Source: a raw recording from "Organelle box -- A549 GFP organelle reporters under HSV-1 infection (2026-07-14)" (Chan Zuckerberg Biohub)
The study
Live A549 human lung adenocarcinoma cells, each well carrying one GFP-tagged organelle marker, are filmed uninfected or infected with mCherry-tagged herpes simplex virus 1 (HSV-1) at MOI 3.

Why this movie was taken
It is one field of a collection imaging organelle reporters with and without infection; this marker has 32 infected fields (wells C2, D2) and 18 uninfected ones (A2, B2). This well received virus. Top left: GFP, labelled EDC4 (P-bodies) by the archive; the name is doubtful, because the pattern matches ATG101 (autophagosome formation sites) on other plates and two lines may have been swapped. Top right: label-free phase, one plane. Bottom left: viral mCherry, which reports infection by filling infected cells, one plane. Bottom right: Hoechst (DNA), one plane. Spinning-disk confocal, 0.351 µm per pixel; 6 frames at 0, 3, 6, 9, 12 and 15 h after virus addition. GFP is a maximum projection that may not span the cells' whole depth. Fluorescence is reduced in size, at gamma 0.7 and fixed contrast; the brightest parts can saturate. Bleaching, drift and focus are uncorrected. Cells can move, divide or detach unseen between frames. The field was not chosen for what it shows.

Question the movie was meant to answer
Do the GFP pattern, cell shape, nuclear DNA stain and viral mCherry signal change over 15 h after virus addition, and if so, when and in which cells?

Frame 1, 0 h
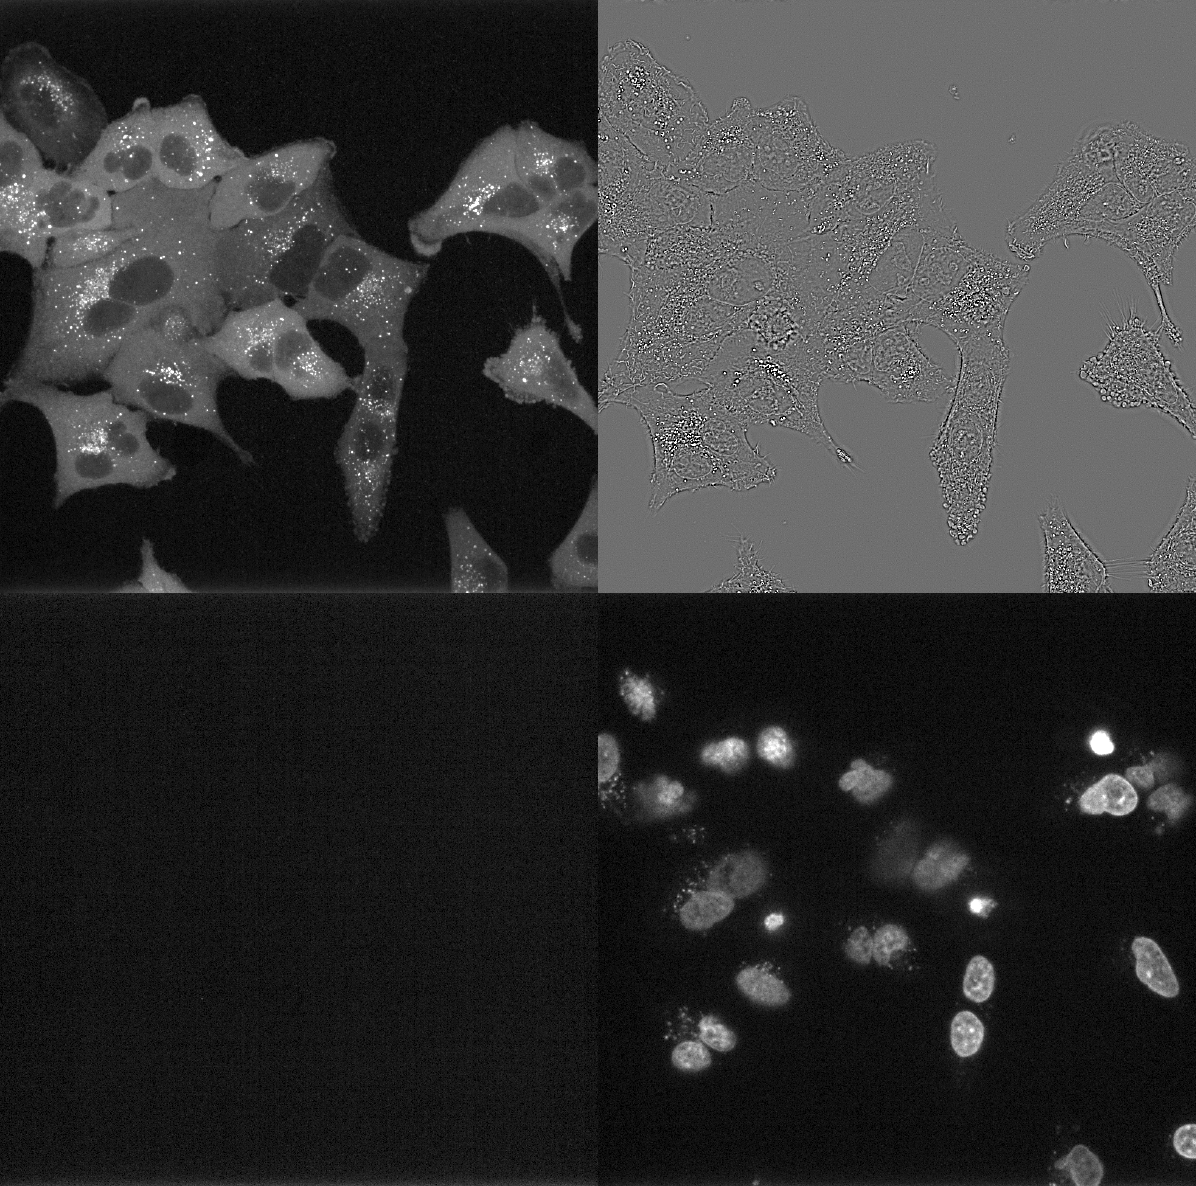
These A549 lung epithelial cells are about to show how a cytoplasmic assembly and the nucleus respond as HSV-1 takes over. If the GFP is on EDC4, its puncta are P-bodies, where the decapping machinery gathers with untranslated mRNA. If it is on ATG101, they are sites where the ULK1 complex starts autophagosomes. HSV-1 could disturb either one: in other work its vhs nuclease degrades mRNA (PMC7925104), and ICP34.5 restrains autophagy by binding Beclin-1, though the effect depends on cell type (PMC9655901). Incoming capsids deliver DNA to the nucleus, where replication compartments can later push host chromatin aside. At MOI 3 most cells should receive virus, though not in equal doses.

At 0 h no cell has detectable viral mCherry, as expected before viral genes are expressed. The cells are spread and attached, mostly in a cohesive island. The tagged protein is diffuse in the cytoplasm, largely excluded from nuclei, and concentrated in many small puncta, often clustered beside the nucleus; the pattern alone does not settle its identity. The culture is already heterogeneous: several cells have paired or lobed nuclei, and a few bodies are compact and intensely Hoechst-stained. One of these, inside the island, sits in a small round, blebbed cell that still carries GFP puncta, so it is a cell under stress, engulfed or wedged between neighbours, rather than a bare remnant; the others are probably dying cells or debris. Hoechst specks beside some nuclei may be dye in lysosomes or engulfed DNA. These abnormalities precede any viral expression, so they cannot later be credited to infection.

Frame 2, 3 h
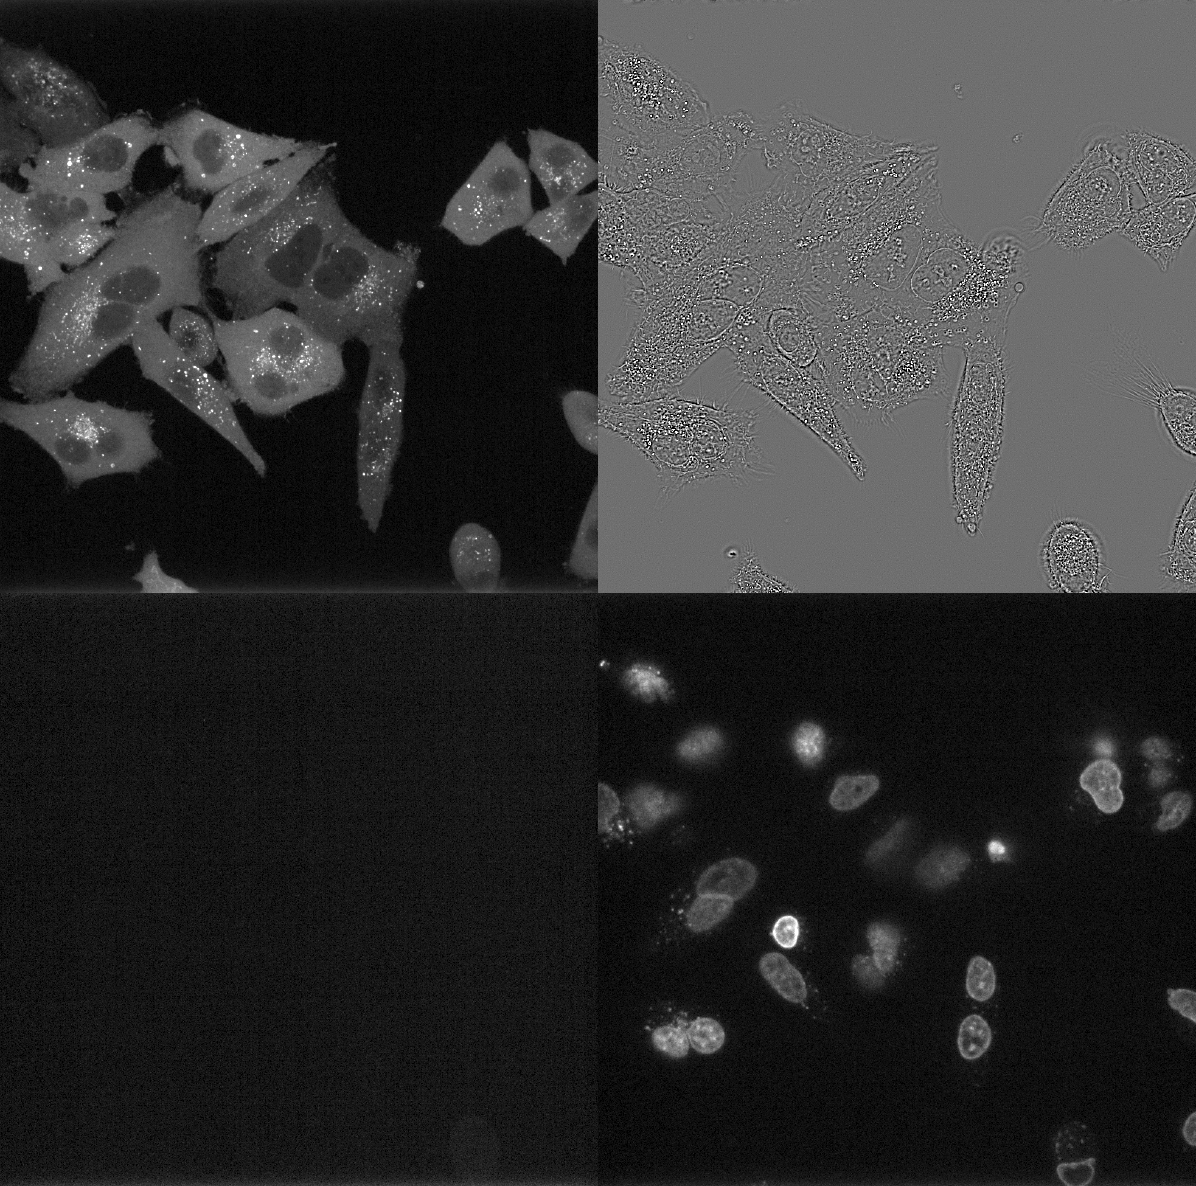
The first cell appears to have entered viral gene expression: very faint mCherry now fills a cell near the lower edge of the field, while every other cell remains at background. That cell was spread and angular at 0 h and is now a rounded oval. Its Hoechst stain has moved from fairly even to a rim around a dim interior, as expected if replication compartments are displacing host chromatin, but its nucleus is cut by the field edge and focus also sharpens rims elsewhere. Its puncta persist.

Other cells are retracting without detectable mCherry. Gaps open within the island, the right-hand group draws in, and retraction fibres trail from some edges; cell cover falls from about 43% to 38% of the field. In two uninfected fields cells spread further over the same interval (cover up from 55–57% to 66–67%), so ordinary motility is a poor explanation. Virus that has entered but not yet made visible mCherry may be weakening adhesion, though something else specific to this well is not excluded. The tagged protein still forms puncta, without a consistent loss.

The small round island cell now shows a rounded nucleus with a bright Hoechst edge and GFP puncta around it, so it is a living or at least intact cell pressed among its neighbours.

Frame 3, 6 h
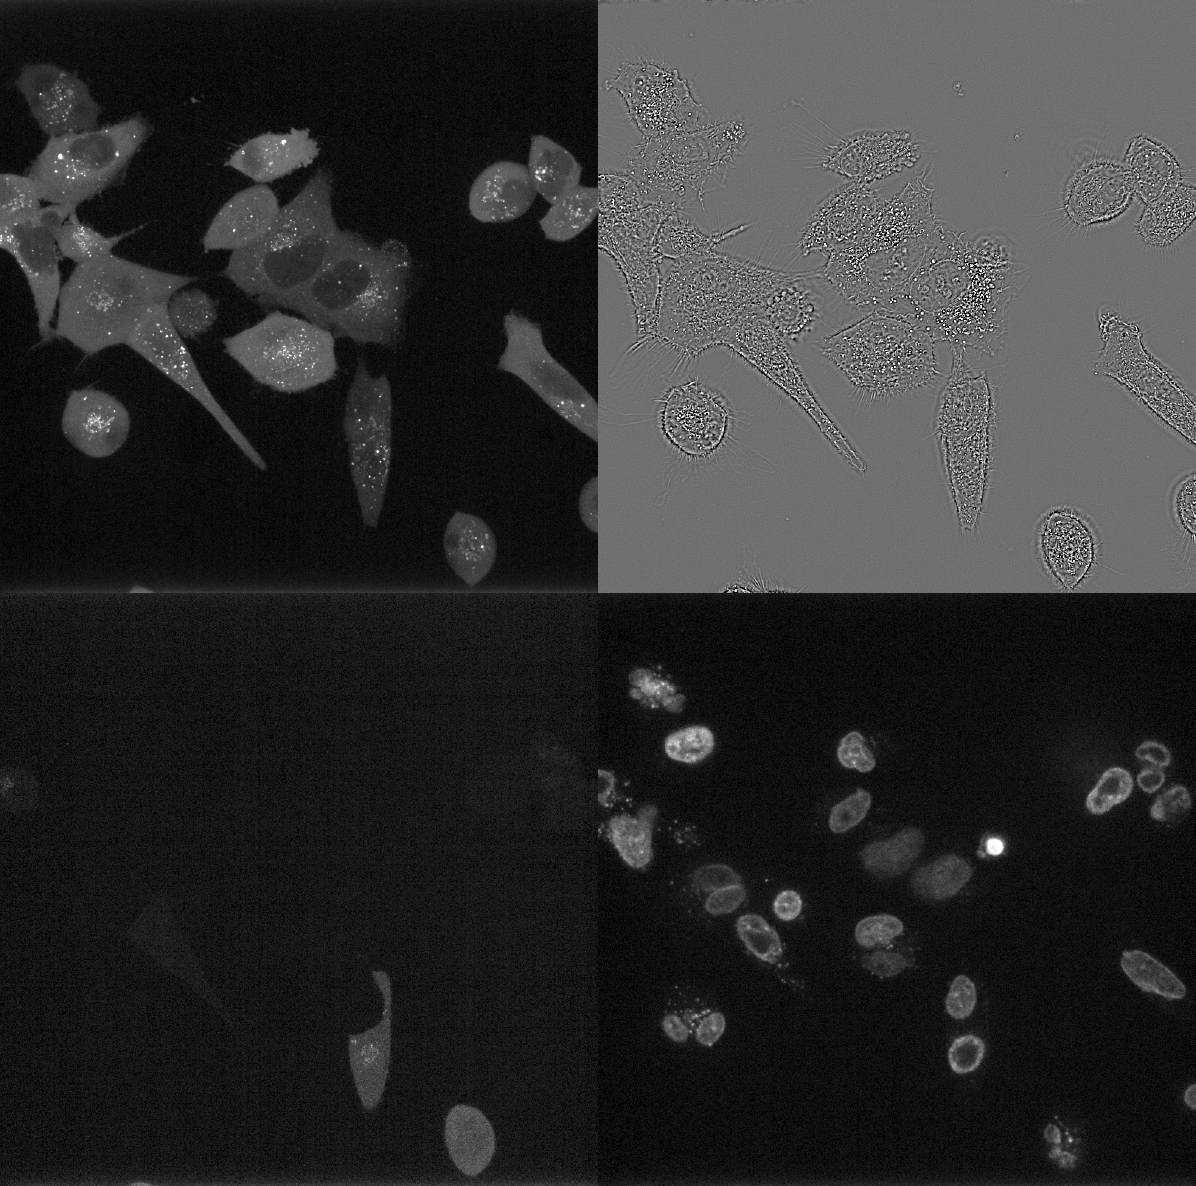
Viral gene expression is now clear in three cells, hours apart from their neighbours. The first cell's mCherry has brightened, a cell mostly outside the lower edge shows a positive sliver, and a third cell, in the spindle below the island, has turned on. That spindle is really two cells: mCherry stops at a curved border that excludes the upper part, so one cell expresses strongly while its partner does not. In the infected one, Hoechst rims a dim interior where at 3 h it was filled with bright clumps, as expected if replication compartments push chromatin outward, and granular mCherry overlies the nucleus. The tailed island cell is faintly positive and has a similar rimmed nucleus. Very faint signal also appears at the left edge and in the right-hand group. The first cell's nucleus shows as small separate bodies, probably because the focal plane cuts only parts of it.

Retraction, not mCherry, dominates this interval. Cell cover drops to about 26% of the field, the steepest loss so far; the island has split into left and right clusters joined by thin processes, and the lower-left binucleate cell has rounded up on retraction fibres. Uninfected cells spread to over 70% cover by this time. Infection before detectable reporter could explain this: in fibroblasts HSV-1 lowers expression of integrin-adhesion genes within 8 h through vhs (PMC7925104). That mechanism is not tested here.

The tagged protein keeps its puncta in mCherry-positive cells, so early expression does not abolish these assemblies. The dark nuclear gaps in its diffuse pool weaken as cells contract, including in the large island cell, which has no detectable mCherry; cytoplasm piling over the nucleus would do this.

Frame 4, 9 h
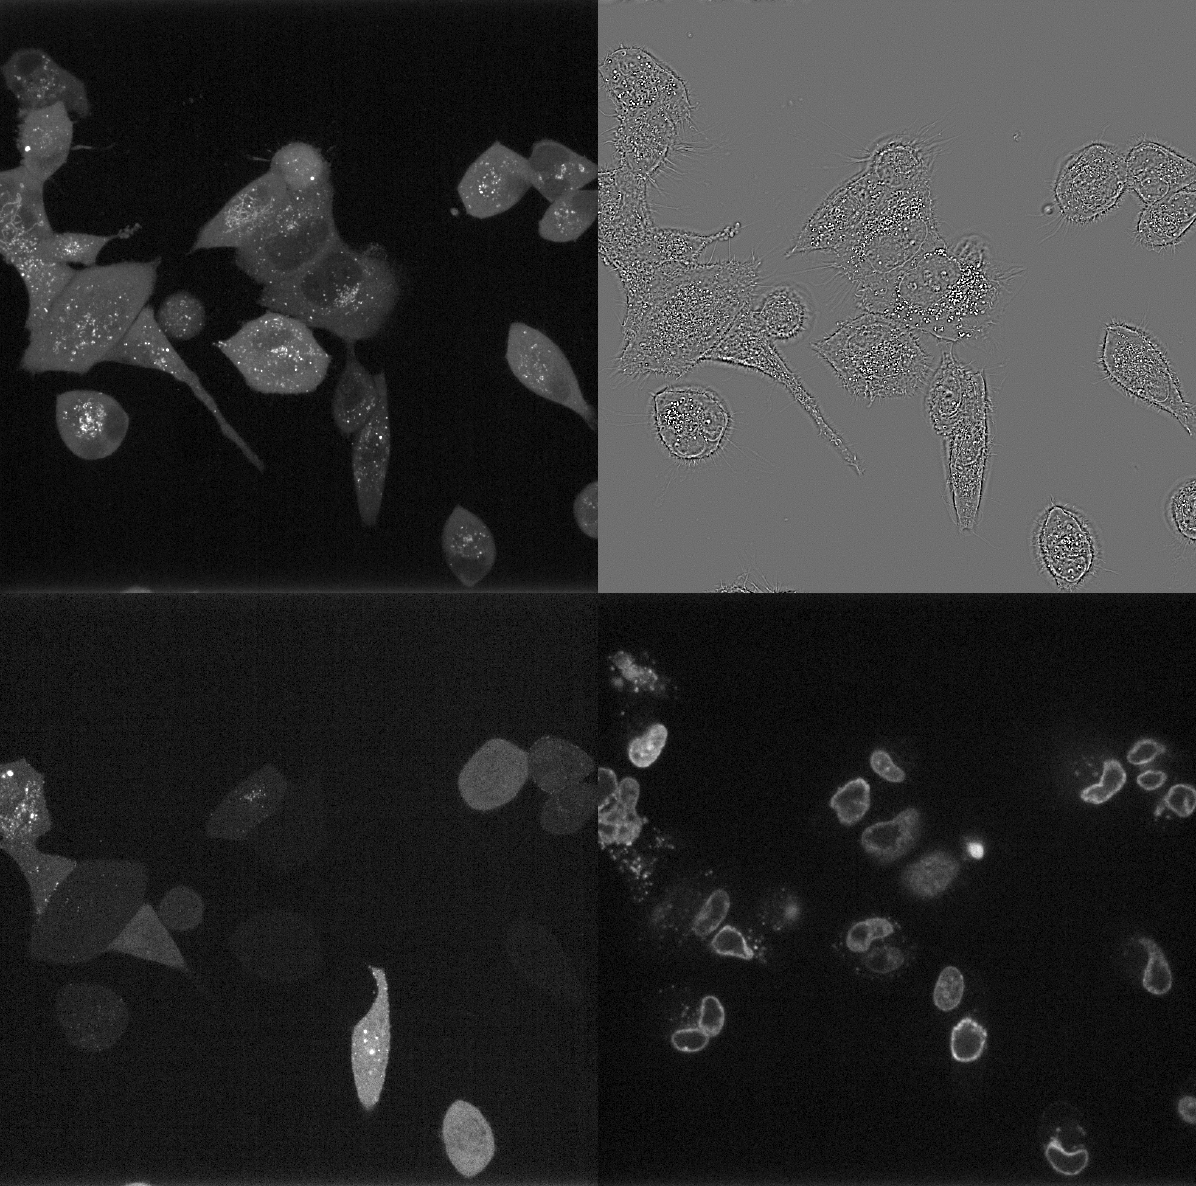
Infection has become widespread, but cells are still at different stages. mCherry now fills the left-edge cells, the tailed cell, the right-hand group, the small round cell beside the tailed cell and the oval upper island cell and, more faintly, the large island cell and the lower-left binucleate cell. The spindle's partner, the angular cell above the left edge, the round cell capping the upper island and an island cell fringed with fibres are still negative. Unequal viral dose or differences in starting expression could explain the spread; in other HSV-1 work onset varies by more than 3 h even at MOI 5 (PMC5671993).

Nuclei change alongside it: both nuclei of the binucleate cell went from fairly even Hoechst to rims around dim interiors, and the tailed cell and right-hand group also have rims. The spindle's mCherry-negative partner, now plainly separate, keeps an even nucleus, as do the fibre-fringed and left-edge angular cells. Uninfected fields at this age keep filled nuclei. This strengthens the case for replication compartments displacing chromatin, though focus still contributes to individual nuclei. The first cell's nucleus is now a clear crescent with a dim interior.

In the left-edge cells and the oval upper island cell, the tagged protein forms threads near the nucleus, where mCherry is granular. Threads would be unusual for droplet-like P-bodies and may reflect membrane association. Puncta persist elsewhere. The infected spindle cell now holds a few discrete mCherry bodies within its diffuse fill.

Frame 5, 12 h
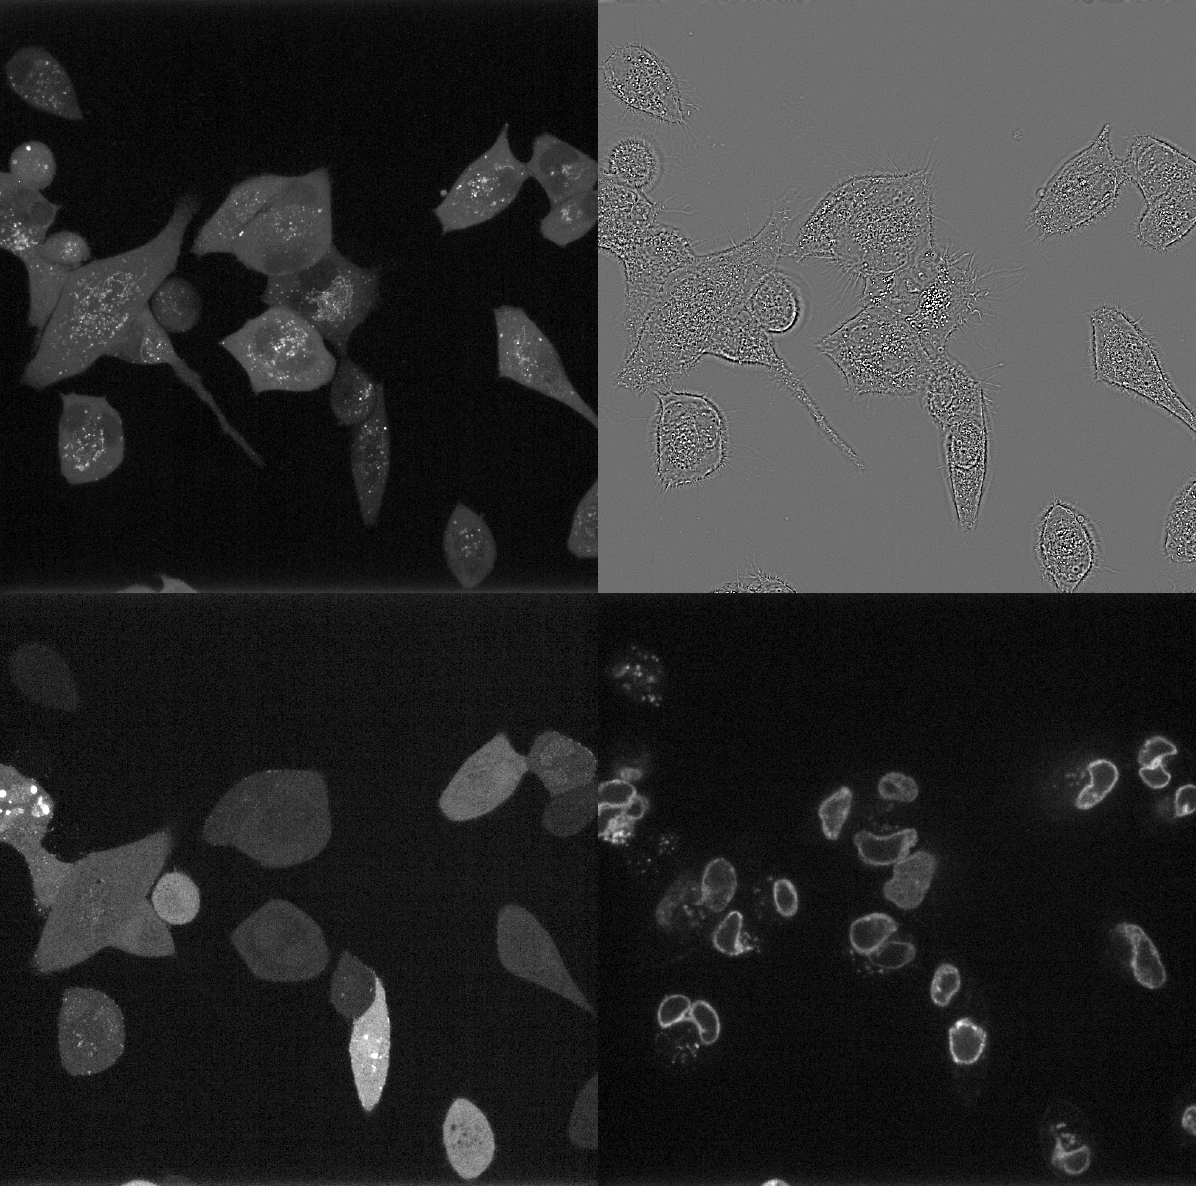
Viral gene expression has now reached nearly every cell. The spindle's formerly negative partner has turned on, and its even Hoechst has become patchy with a brighter rim, which supports the link between infection stage and chromatin displacement. The upper-left cell and the round cell that capped the upper island have also turned on. The small round cell beside the tailed cell has overtaken several neighbours that turned on earlier, so accumulation rates differ as well as onset. One fibre-fringed island cell still lacks clear mCherry and keeps a fairly even nucleus, so its retraction fibres cannot be credited to detectable expression. The round left-edge cell is also still negative, and a small body beside it, with GFP puncta but no visible nucleus, has only a few mCherry specks.

In the left-edge cells, some mCherry now sits in larger bodies, the biggest growing from about 9 to 25 µm², perhaps viral protein collecting in membrane compartments or aggregates. Rounding is not a one-way response: the binucleate cell has partly respread, the capping cell has flattened into the island, and one right-hand cell has elongated. The island's compact Hoechst body is gone, through detachment or a focus shift.

The tagged assembly is at its most thread-like here: long, branching threads run through the mCherry-positive large island cell and the mCherry-negative fibre-fringed cell, among puncta. Threads are therefore not tied to detectable viral expression. Similar threads appear in another infected field of this well but not obviously in the uninfected fields compared, so a response to infection below detection or to stress remains possible.

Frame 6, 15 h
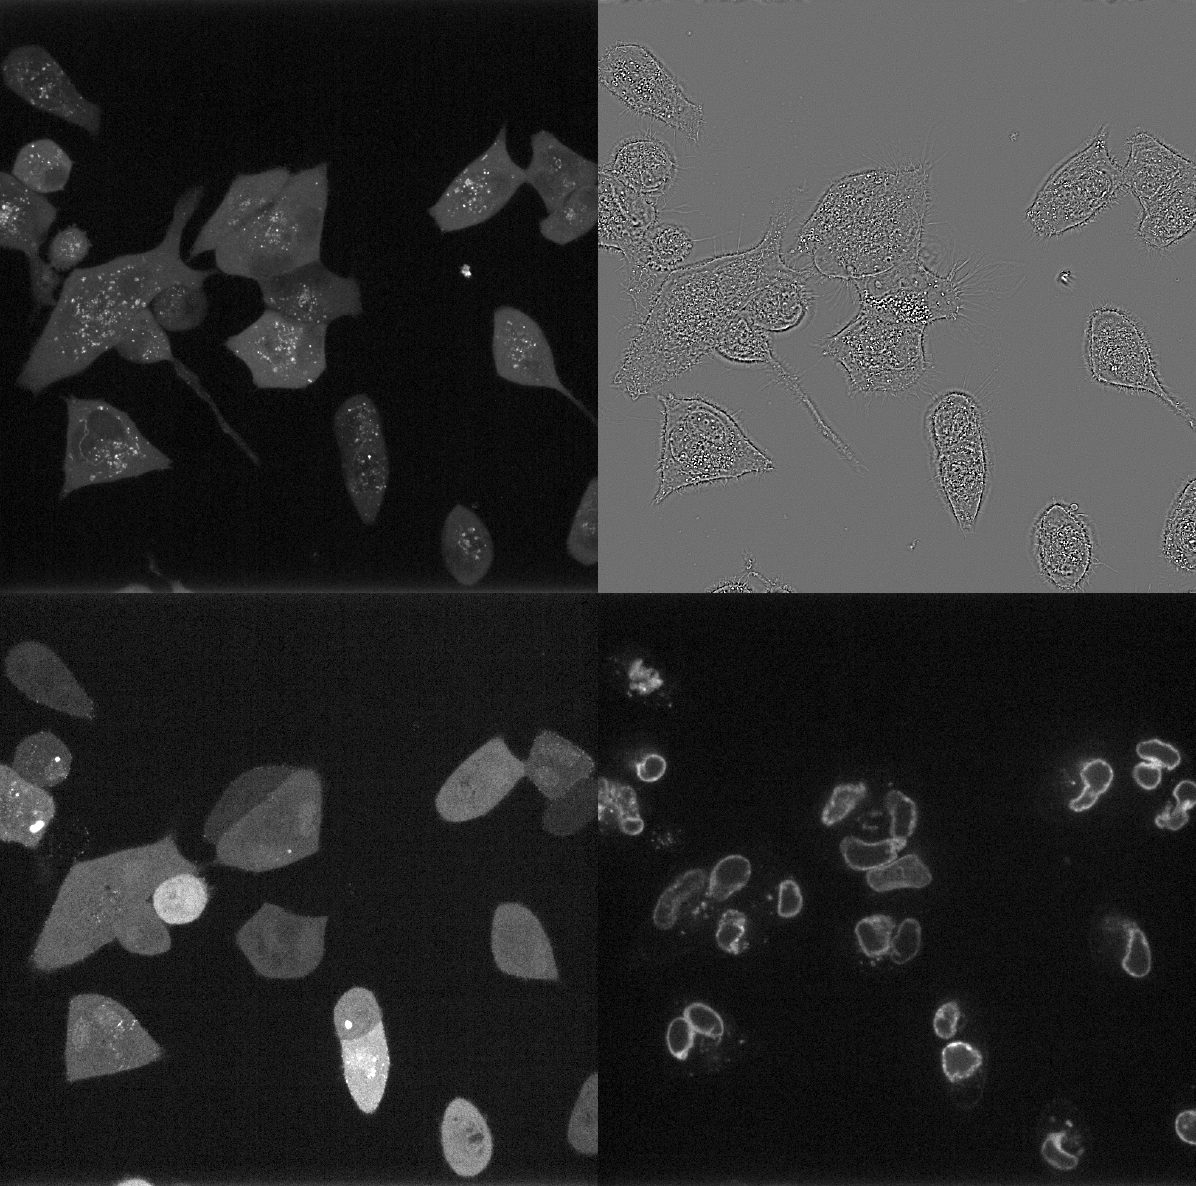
Infection keeps spreading through cells at different stages. The round cell at the left edge turns on mCherry, and its nucleus, filled at 9 h, is now a sharp rim: a second cell, after the spindle's partner, in which chromatin displacement comes with reporter onset. The spindle's partner brightens strongly. Each of these two late starters holds one large mCherry body within 3 h or so of turning on, so such bodies do not require long infection; they could even be material taken up from a neighbour. Most infected nuclei now have Hoechst rims, some beaded or clumped, consistent with replication compartments confining host chromatin to the nuclear edge. In the binucleate cell mCherry is about 1.4 times brighter over the nuclei than beside them, and less so in one upper island cell and the large island cell, so some tagged viral protein may be accumulating there.

The fibre-fringed cell still has no clear mCherry and a fairly filled nucleus: perhaps uninfected, delayed or restricted. Its neighbours do not detach en masse; the binucleate cell even spreads into a triangle, with about 70% more area than when it was roundest at 6 h. The left-edge cell's lower arm has withdrawn, leaving a faint remnant. The mCherry specks nearby lie over and around the small GFP-bearing body, which shows no nucleus and no cell-filling mCherry; it may be an anucleate fragment with viral debris on or in it.

Tagged puncta survive well into infection. They look fewer and coarser in the large island cell, and a curved thread borders the binucleate cell's nuclei; neither identifies the marker. As the binucleate cell flattens, the dark nuclear gaps in its diffuse GFP show again, which fits overlying cytoplasm, not entry into the nucleus, as the reason they had faded.

